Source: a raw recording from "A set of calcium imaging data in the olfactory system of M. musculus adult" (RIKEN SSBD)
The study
In vivo two-photon GCaMP imaging of the adult mouse olfactory system, from sensory neurons to mitral/tufted cells, comparing activity during different kinds of nasal airflow and during odors at several dilutions.

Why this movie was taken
It is one of many recordings, here valeraldehyde 1:1000 with periodic airflow (one artificial sniff per 0.6 s); a companion movie uses continuous airflow. Odor, dilution, airflow and cell type (mitral/tufted cells, probably dendrites in glomeruli of the olfactory bulb) are inferred; the GCaMP variant is not recorded. Both panels show the same 509 x 24 µm strip, 0.66 µm per pixel. Top: fluorescence, gray, fixed contrast, lightly smoothed. Bottom: dF/F against the mean of 41-46 s, 4 µm blur: black no change, red +30%, yellow +80%, white +150% or more, blue -25%, cyan -50%. There are 188 frames, 0.106 s apart, each the mean of 3 scans, covering 41.0-60.8 s of a 315 s recording. The first of six odor presentations is inferred to start at about 48 s; its end is not given. There are no stimulus or breathing traces, and no motion or bleaching correction. The recording was not chosen for what it shows and may be uneventful.

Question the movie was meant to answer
Does fluorescence in this strip change around the odor presentation or with the sniff cycle, and if so where, when and in which direction?

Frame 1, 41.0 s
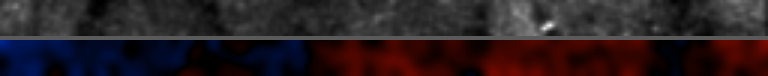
The strip probably crosses several glomeruli of the olfactory bulb, where sensory axons carrying the same odorant receptor excite the apical dendrites of mitral and tufted cells. Spiking and synaptic drive let calcium into those dendrites, and GCaMP brightens as it binds that calcium, with a lag that smooths fast activity. Local interneurons, including periglomerular and granule cells, inhibit the same cells, so known odor responses include both increases and suppression. Airflow matters too: in other work, many sensory neurons respond to the mechanical force of air, and sniffing can pace the bulb without odor. Here a puff every 0.6 s will carry valeraldehyde, an aldehyde likely to activate only some glomeruli.

At 41.0 s, about 7 s before the inferred odor onset, the network is in its airflow-only state. The neuropil glows dimly and unevenly, with darker gaps that may be glomerular borders or vessels, and one compact bright structure, perhaps a strongly labelled process or cell. Calcium signal sits modestly above its own baseline mean across much of the half containing that structure, and slightly below it toward the opposite end. This split could reflect glomeruli at different sniff phases, spontaneous activity, or slight tissue movement; one frame cannot separate them.

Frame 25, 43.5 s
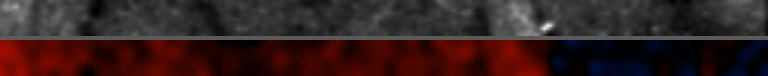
The bulb is already rhythmically active before the inferred odor onset, probably because mechanically sensitive sensory neurons fire with each airflow pulse and drive mitral/tufted dendrites. Calcium signal at the end far from the compact bright structure, in the central neuropil and in the bright patch beside that structure falls by about 15% at 41.4 s, rises above baseline by 42.3 s, drops again at 42.7 s and is high at 43.5 s. Arranged by phase of the 0.6 s cycle, these moments fit one repeating rise and fall.

Neuropil beyond the compact structure peaks about 0.1 s earlier in the cycle than the centre, and the far end slightly later; the territory between those last two swings much less, by about 5%, and lags both. Borders between rhythms recur at fixed tissue positions, suggesting separate glomeruli with their own balance of sensory drive and inhibition. This favours the sniff-phase reading of the split at 41.0 s. The tissue stays in place, and the same strip under continuous airflow, in a companion recording, shows no such rhythm. Heartbeat or ordinary brain pulsation is therefore an unlikely cause.

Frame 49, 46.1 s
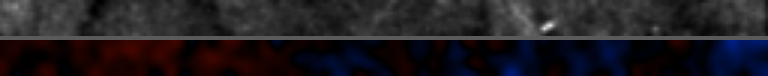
The bulb keeps cycling with airflow before the inferred odor onset, with no sustained change. Aligned to the nominal 0.6 s period, calcium beyond the compact structure is high early (44.0 s), the centre and the adjacent bright patch follow (45.2 s), and the far end comes later (43.5 and 44.8 s). At 46.1 s most neuropil is sinking from that peak, so its weak signal is a phase, not a decline.

The territory between far end and centre follows the same period with its smaller swing. It is low at 44.0 s, high at 44.8 s, and still near baseline when its neighbours are low at 44.4 s, so it lags them.

That neighbour order is hard to explain by one wave sweeping the strip. It fits glomeruli with their own latencies, probably set by sensory input timing, local inhibition and the mix of tufted and mitral cells, which lock differently to the sniff rhythm in other work (PMC7378796). The compact structure stays steady while the patch swings, arguing against uniform focus changes.

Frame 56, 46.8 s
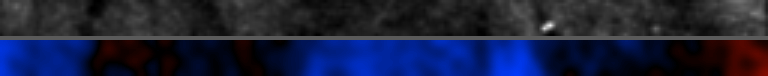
Still before the inferred odor onset, the bulb completes about one airflow cycle, probably paced by mechanosensory input. The far end, centre and bright patch are 10-18% below baseline at 46.3 s. Centre and patch are back about 10% above it by 46.4 s, while the far end is still negative, and all three are 12-18% above at 46.5 s. Such a step suggests a burst of excitation in their dendrites, with the far end starting about 0.05-0.1 s late. Centre and patch fall below baseline by 46.7 s while the far end stays high through 46.6 s, so its whole response is shifted.

The lagging territory contains two delays: its part beside the far end peaks at 46.6 s, whereas its part beside the centre is slightly low at 46.5 s and highest at 46.7 s, about a quarter of a cycle after the centre. Delayed input or inhibition could do this. By 46.8 s the opposite edge, beyond the compact structure, brightens again, as it did at 46.3 s. Falls this quick need fast calcium clearance and a fast GCaMP, unless blood or tissue signals locked to the airflow contribute.

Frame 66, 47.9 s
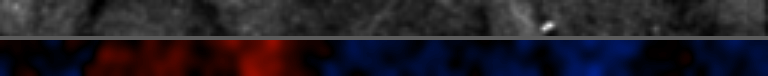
The bulb runs through nearly two more airflow cycles with no sign of an odor response yet, at an interval ending around the inferred onset. Dendrites at the opposite edge lead again: they are already active at 46.8 s and, with the neuropil beyond the compact structure, at 47.6 s, before the centre rises fully. Centre and bright patch rise by 47.0 and 47.7 s, and by 47.9 s they have sunk just as the whole lagging territory peaks, supporting delayed input or inhibition there.

The far end is the most variable. Its calcium climbs to about 20% above baseline at 47.1 s, locally nearly 30%, but one cycle later peaks at only about 8%, at 47.8 s, while the patch repeats its rise and the centre weakens only a little. Glomeruli thus seem to vary independently from puff to puff, probably through changing sensory drive or inhibition, which argues against whole-field motion. Single-cycle changes this size cannot be credited to odor.

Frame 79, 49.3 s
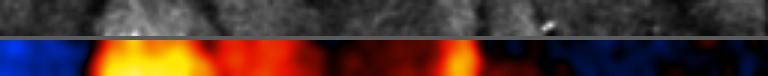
Some glomeruli now appear to respond to valeraldehyde, about 1.2 s (roughly two airflow pulses) after the inferred onset. The cycles through 49.0 s stay within the airflow-driven range. By 49.3 s, calcium in the territory beside the far end jumps to 70-80% above baseline, while its neighbour toward the centre reaches about 35%. A narrow zone at the centre's edge, beside the bright patch, rises by 55-60%, so the centre is not a single unit. The rest of the centre and the patch are slightly positive at a moment when their airflow trough is due, so they too are beginning to respond.

The sharp borders, and an approximately 80 µm span for the strongest territory, fit individual glomeruli receiving different odorant-receptor input. Sensory axons are probably exciting mitral/tufted dendrites there, with the delay partly reflecting odor delivery. The far end's dip is no deeper than its usual trough, as at 48.1 s, so it is not evidence of odor inhibition. The selective rise, with the compact structure in place, argues against motion; whether it persists remains to be seen.

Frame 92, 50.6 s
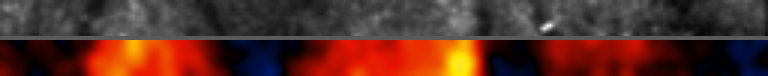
Valeraldehyde probably recruits a broad set of glomeruli in two bursts. By 49.5 s, calcium in the territory beside the far end exceeds 150% above baseline. Its neighbour, the narrow zone and the bright patch roughly double, and the centre reaches about 60%. Most sag at 49.8 s and rebound at 50.0-50.1 s, about one airflow period after the first peak. The same glomeruli also peak twice, equally spaced, under continuous airflow in the companion recording, so pulsed odor delivery is a likelier cause than airflow force. A third, smaller burst in the narrow zone and centre begins at 50.5 s. Neuropil beyond the compact structure joins late, reaching 22-26% at 50.4-50.5 s, about twice its earlier peaks.

The far end instead stays 12-23% below baseline through 50.5 s, missing two expected airflow-driven rises. Its dip at 49.3 s, earlier read as an ordinary trough, may therefore have begun odor-linked suppression. This is mainly a loss of peaks, although its outer half also sinks below its usual trough. It recovers at 50.6 s as the strongest territory falls to about 40%, consistent with lateral inhibition from active glomeruli, though lost sensory drive could also explain it.

By 50.6 s the neighbour has sunk to baseline. The main response is waning, perhaps through odor removal, adaptation or inhibition.

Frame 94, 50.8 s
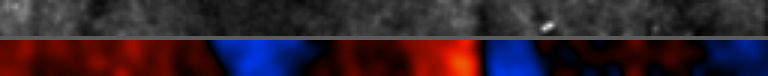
The glomeruli are falling out of the last burst, but not all to the same level. The narrow zone loses about half its excess calcium in 0.2 s yet remains about 35% above baseline, the most persistent response here. The territory beside the far end sinks to about 10%, and the centre to slightly less, probably as sensory drive lapses between pulses and dendrites clear calcium.

The far end rises to nearly 20% at 50.7 s, close to its expected airflow phase and usual size, so its suppression has lifted, at least for this pulse.

The neighbour and bright patch drop steadily to about 16% below baseline. The neighbour is falling alongside the centre. At this phase it would previously have been nearing its peak, so post-excitatory inhibition or an odor-shifted rhythm is plausible. The steady compact structure and these sharp local differences argue against a uniform focus change.

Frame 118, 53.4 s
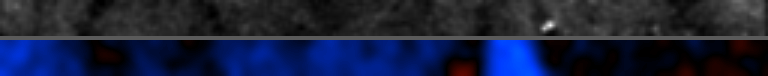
The bulb moves from odor-evoked excitation into a mixed aftermath of local suppression and resumed airflow rhythm. The neighbour stays 20-24% below baseline through 51.7 s, then partly recovers, averaging about 10% below. The bright patch keeps pulsing from a lowered level: its troughs stay near 25% below baseline, while its peaks climb pulse by pulse from 17% below at 51.3 s to near baseline at 53.1 s. Sustained suppression now explains both better than the odor-shifted rhythm I suggested at 50.8 s. Both fall below baseline after odor under continuous airflow too, so rhythmic puffs are not required. Both had been strongly excited, so inhibition from periglomerular or granule cells, sensory adaptation or slow after-hyperpolarization could all contribute.

The territory beside the far end is no longer elevated, dipping to about 12% below baseline at 51.7 s before nearing it. The narrow zone keeps a residual response only with each pulse: it peaks at 42-46%, every 0.6 s from 51.3 s, and returns near baseline between peaks.

The far end and centre again rise at 51.3 and 52.5 s, while neuropil beyond the compact structure leads at 51.2 and 52.3 s, close to pre-odor timing. Airflow is thus probably still driving these dendrites. Such opposed, local changes make bleaching or focus drift unlikely as the main cause.

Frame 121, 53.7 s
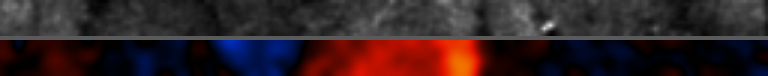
The bulb takes another airflow pulse after the odor response, and its glomeruli answer in sequence. Neuropil beyond the compact structure is slightly active by 53.5 s. Dendrites in the centre then go from just below baseline to about 16-20% above it at 53.6-53.7 s, two airflow periods after their rise at 52.5 s. The step takes about 0.1 s, suggesting synchronized, probably mechanosensory, drive. The narrow zone reaches about 43%, roughly twice the centre, consistent with its residual odor response riding on the airflow rhythm.

The bright patch climbs from about 24% below baseline only back to baseline. It therefore still receives phasic excitation, but from a lowered level, which favours tonic inhibition or after-hyperpolarization over complete loss of sensory drive. The far end stays below baseline until 53.7 s, starting later than the centre as it did before odor.

The neighbour moves from about 16% below baseline to 8% below. Both values are lower than at the same phases before odor, so it too seems to pulse weakly from a depressed level.

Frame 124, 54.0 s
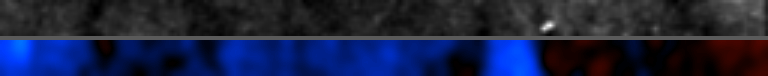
The glomeruli are relaxing out of the airflow pulse, while those that lead the cycle begin to answer the next. The centre falls from about 20% above baseline to 13% below within 0.3 s, and the bright patch sinks to about 25% below. Dendrites there are probably clearing calcium as sensory drive lapses, perhaps helped by feedback inhibition. The far end managed only about 4% above baseline before dropping to nearly 20% below, a weak answer to this pulse.

The neighbour gives the more telling result. It still crests late, at about 6% below baseline at 53.8 s as centre and patch sink, then falls to about 13% below. Before odor the same delayed crest rose above baseline. Its rhythm therefore survives on a lowered level, which fits tonic suppression better than a lost or retimed input, although reduced sensory drive remains possible.

The narrow zone reaches baseline by 54.0 s, so its residual odor response no longer bridges the pulses. By then the opposite edge and parts of the neuropil beyond the compact structure have turned slightly positive, again leading the cycle and arguing against a strip-wide loss of focus.

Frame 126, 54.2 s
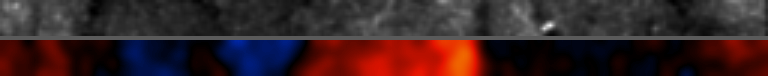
The bulb answers the next airflow pulse, one 0.6 s period after the last, in much the same order. Dendrites at the opposite edge peak first, about 15% above baseline at 54.1 s, and are already fading as the centre climbs from 13% below baseline at 54.0 s to about 20% above by 54.2 s. This probably reflects differently timed mechanosensory input.

The narrow zone again reaches about 42%, having been near baseline at 54.0 s. What lingers there therefore looks like stronger pulse-locked drive rather than slowly clearing calcium, though its cause could be residual odor or changed inhibition.

The bright patch again recovers only to baseline, from about 25% below, which repeats the lowered but still phasic drive seen at 53.7 s. The far end stays below baseline until 54.1 s, then rises to about 8% above it, lagging the centre for a second pulse. The neighbour recovers only to about 8% below baseline, still short of its pre-odor level at this phase.

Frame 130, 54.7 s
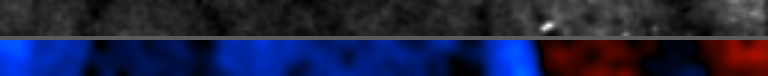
The glomeruli relax from the airflow pulse while the leading ones begin the next, and the two halves of the lagging territory both give a small late crest from different levels. The far end responds more strongly than on the previous pulse, reaching about 15% above baseline at 54.3 s. The part beside the far end then rises just above baseline at 54.4 s, as the centre sinks, so its delayed rhythm survives.

The neighbour crests only at about 6% below baseline before sinking to 16% below. Because the territory beside the far end had the stronger odor response yet is now closer to baseline, lingering suppression does not simply scale with prior excitation. That makes glomerulus-specific inhibition or reduced sensory drive likelier than after-hyperpolarization alone.

The centre and bright patch fall to about 11% and 24% below baseline by 54.7 s, while the narrow zone dips only slightly. Neuropil beyond the compact structure and the opposite edge rise meanwhile, about 0.6 s after the edge's last peak, keeping pace with airflow.

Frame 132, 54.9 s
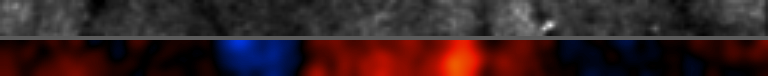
The bulb answers the next airflow pulse in its familiar order, and local suppression may be easing. Dendrites at the opposite edge and neuropil beyond the compact structure, already active at 54.7 s, fade as the centre climbs from about 11% below baseline to 16% above by 54.9 s. The far end is still below baseline at 54.8 s and about 7% above it one frame later, so it lags the centre for a third pulse, probably through later sensory input or early inhibition.

The bright patch is the novelty: it rises from about 24% below baseline to 13% above, whereas the last two pulses brought it only to baseline. Weaker inhibition or stronger drive could explain this, but one pulse does not establish recovery. The narrow zone reaches about 37%, still the strongest response, though it may not have peaked.

The neighbour is about 10% below baseline. Its crest normally comes later, so the coming phase is the better test of its suppression.

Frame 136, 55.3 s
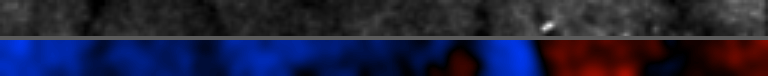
The glomeruli relax from the airflow pulse, and the neighbour again shows its old delayed response, on a lowered level. As the centre sinks, the neighbour's calcium recovers from about 10% below baseline to 4-5% below at 55.0-55.1 s, then falls to 14% below by 55.3 s. Phasic drive therefore survives there, but a third pulse without a positive peak supports continuing suppression, through inhibition or reduced sensory input. The territory beside the far end touches baseline at 55.0 s and then sinks to about 10% below.

The narrow zone peaked at 54.9 s, at about 37%, below the 42-43% of the two pulses before, and is near baseline by 55.2 s. Its residual odor response may be fading. The bright patch falls again to about 20% below baseline, a slightly shallower trough than before its better peak.

By 55.3 s the neuropil beyond the compact structure has abruptly become about 10% positive, 0.6 s after its last rise, leading the next cycle.

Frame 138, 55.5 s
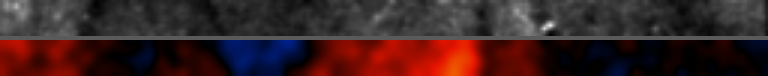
The bulb answers another airflow pulse on schedule, about 0.6 s after the last, and the bright patch again takes part above baseline. It moves from about 19% below baseline at 55.3 s to slightly above at 55.4 s and 12% above by 55.5 s. This second positive peak strengthens the case for easing inhibition or returning sensory drive, although its preceding trough was still deep.

The narrow zone jumps from near baseline to about 36%. That is still about twice the centre, so its enhanced pulse-locked drive persists, but it matches the lower peak of 54.9 s and not the 42-43% before it, so slow fading remains likely. Dendrites in the centre rise to about 19%. The far end trails only slightly, near baseline at 55.4 s and about 15% above by 55.5 s, and the territory beside it recovers to around baseline.

The neighbour has recovered only to about 7% below baseline, before its expected later crest. The leading neuropil beyond the compact structure has meanwhile returned to baseline, preserving the sequence.

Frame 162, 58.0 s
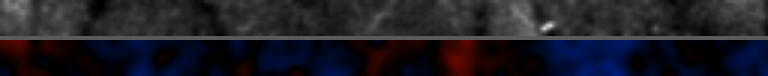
The bulb runs through about four more airflow cycles with its post-odor pattern slowly loosening. The neighbour gives one sign: at 56.8 s it touches baseline, its best value since the odor response, with only the part beside the centre slightly positive and a narrow strip toward the far end staying low. Its late crests on the next two pulses reach 2-3% below baseline, and its troughs about 10-12% below. Suppression is therefore probably easing, though the average level remains reduced.

The narrow zone still gives the strongest pulse response, about 33% at 56.7 s and 27% at 57.3 and 57.8 s, but sinks slightly below baseline at 56.4 and 57.6 s, so only phasic drive remains enhanced, and it is weakening. The bright patch peaks at 11-14% above baseline on these pulses, and its trough at 57.6 s, about 21% below, is no deeper than before odor, so it has largely recovered its rhythm.

At 57.2 s the centre is active before the far end, and at 55.9 and 57.6 s the opposite edge is active as the far end and bright patch sink, so the airflow sequence persists.

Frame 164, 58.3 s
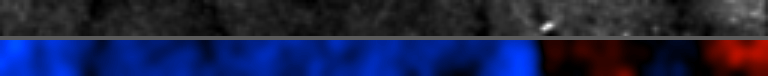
The glomeruli drop into the trough between airflow pulses while the leading ones begin the next cycle. From 58.0 to 58.3 s the far end falls from slightly active to about 19% below baseline, and the bright patch from baseline to a similar depth, both close to their pre-odor troughs. The narrow zone goes from about 9% above to 8% below, so its enhanced drive is still confined to the pulse. Dendrites there are probably clearing calcium as sensory drive lapses, perhaps helped by inhibition.

Both parts of the lagging territory sink too, to about 12-13% below baseline. At 58.0 s, when the centre had already fallen to baseline, the neighbour was near its late crest, only about 2% below. Its delayed rhythm therefore continues, but from a level lower than before odor.

The opposite edge meanwhile reaches about 16% above baseline, on its 0.6 s schedule, with weaker activity in the neuropil beyond the compact structure. The abrupt boundary beside that steady structure fits separately timed glomeruli better than a strip-wide focus change.

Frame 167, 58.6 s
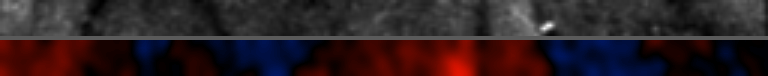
The bulb answers the next airflow pulse in sequence, and its odor aftermath looks weaker. As dendrites at the opposite edge fade from about 16% above baseline, the centre and narrow zone rise from their trough to positive by 58.4 s. The bright patch follows at 58.5 s, and the far end is only slightly positive then and still rising at 58.6 s while the centre declines. These staggered starts probably reflect differently timed mechanosensory input or early inhibition.

The narrow zone peaks near 23%, against 42-46% in the first seconds after odor and 27% on the last two pulses. This suggests its enhanced drive is fading. The bright patch climbs from about 21% below baseline to 19% above, its best peak since the odor response and within its pre-odor range, consistent with eased inhibition or restored sensory drive.

The neighbour moves from about 12% to 5% below baseline as the centre declines, its usual late rise but still from a low level. The territory beside the far end returns only to around baseline.

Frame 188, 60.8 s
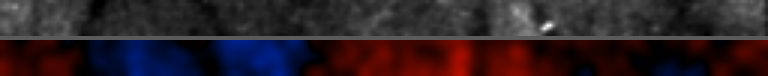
The bulb runs through nearly four more airflow cycles, and what remains is mostly the airflow rhythm. The centre and bright patch are active together at 59.0, 59.6 and 60.8 s, close to multiples of the 0.6 s period, and drop below baseline between pulses as sensory drive probably lapses. At 60.1 s, while they and the far end are 11-18% low, neuropil beyond the compact structure and the opposite edge are already positive, so the leading glomeruli still lead.

The narrow zone reaches about 25% on the first two pulses and 17-18% on the last two, less than twice the centre, which supports its odor-enhanced drive fading. The bright patch peaks at 10-16%.

The neighbour recovers least. Its late crests, at 59.2, 59.9 and 60.5 s, come only 2-6% below baseline, and its average stays about 8% low, while the territory beside the far end averages about 3% low and is at most faintly positive. Reduced excitation or lingering inhibition thus probably outlasts the odor response by about ten seconds. Slow drift could contribute, but not uniformly, since the neuropil beyond the compact structure averages at its baseline.

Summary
Airflow and odor probably excite sensory neurons that drive mitral/tufted dendrites in glomeruli, while local interneurons shape the timing and size of each response. From 41.0 to about 49.0 s, calcium rose and fell with the nominal 0.6 s airflow cycle. The opposite edge led the centre and bright patch by nearly 0.2 s, the far end trailed slightly, and the lagging territory peaked 0.1-0.15 s later, as they sank.

By 49.3 s selected glomeruli probably responded to valeraldehyde. The territory beside the far end exceeded 150% above baseline by 49.5 s; its neighbour, the narrow zone and the bright patch roughly doubled, dipped at 49.8 s and rebounded at 50.0-50.1 s. Neuropil beyond the compact structure rose late, to about 25% at 50.5 s. The far end stayed below baseline until 50.6 s.

Excitation had largely subsided by 51 s. The neighbour and bright patch were then lowered while still pulsing, and the narrow zone kept stronger pulse-locked peaks, which weakened from about 45% to under 20%. By 60.8 s the airflow rhythm dominated again; the patch had nearly recovered, and the neighbour averaged about 8% below baseline.

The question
The movie answers it largely, for one presentation. Fluorescence clearly changes in both directions. Before the inferred onset, and again afterwards, the far end, centre and bright patch oscillate by about 15-20% either side of their mean at a 0.6 s period, the other regions by about 5%. The same tissue under continuous airflow shows no such rhythm, tying it to the pulsed airflow. At 49.3-50.5 s, increases far beyond that range occur in the territory beside the far end, its neighbour, the centre, the narrow zone and the bright patch, while the far end stays 12-23% below baseline. The companion recording shows the same glomeruli excited at nearly the same time, also in two bursts about 0.6 s apart, so the bursts need not come from pulsed airflow. Lower signal then persists in the neighbour and bright patch, in both recordings. Without stimulus or breathing traces, odor causation and exact sniff phase remain inferred, and one presentation per condition cannot show reliability. The detector offset was not subtracted, so true fractional changes may be larger.

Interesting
1. The far end missed two expected airflow peaks while neighbouring glomeruli were strongly excited, then recovered as they faded. With equally strong neighbours but continuous airflow, its outer half dipped only about 10%, and its inner half hardly at all, so the main effect is loss of the airflow-driven peaks. This could be lateral inhibition, which other work finds to be sparse and selective (PMC6367436), or lost sensory drive. Confidence is moderate for suppression, low for mechanism. Test: compare all six presentations, image sensory terminals, and block GABA receptors locally.

2. The narrow zone kept peaks of 35-45% for about five seconds after the main response, falling near baseline between pulses, then faded. Under continuous airflow it was back near baseline by about 51 s, so the after-effect appears only when air is pulsed. Residual odor carried by each puff or altered inhibition could increase its gain. Confidence is moderate. Test: measure odor clearance with a photoionization detector, and compare blank trials.

3. The neighbour kept its delayed airflow peak after odor, but on a level first 20-24% and later about 8% below baseline. The drop also occurs with continuous airflow, so it looks like tonic post-odor suppression rather than a change in timing. It is less excited by odor than the territory beside the far end, yet more suppressed. Confidence is moderate for suppression, low for its cause, because slow drift and blood volume are uncontrolled. Test: phase-average the full recording, add a calcium-insensitive fluorophore, and record sensory input alongside dendrites.

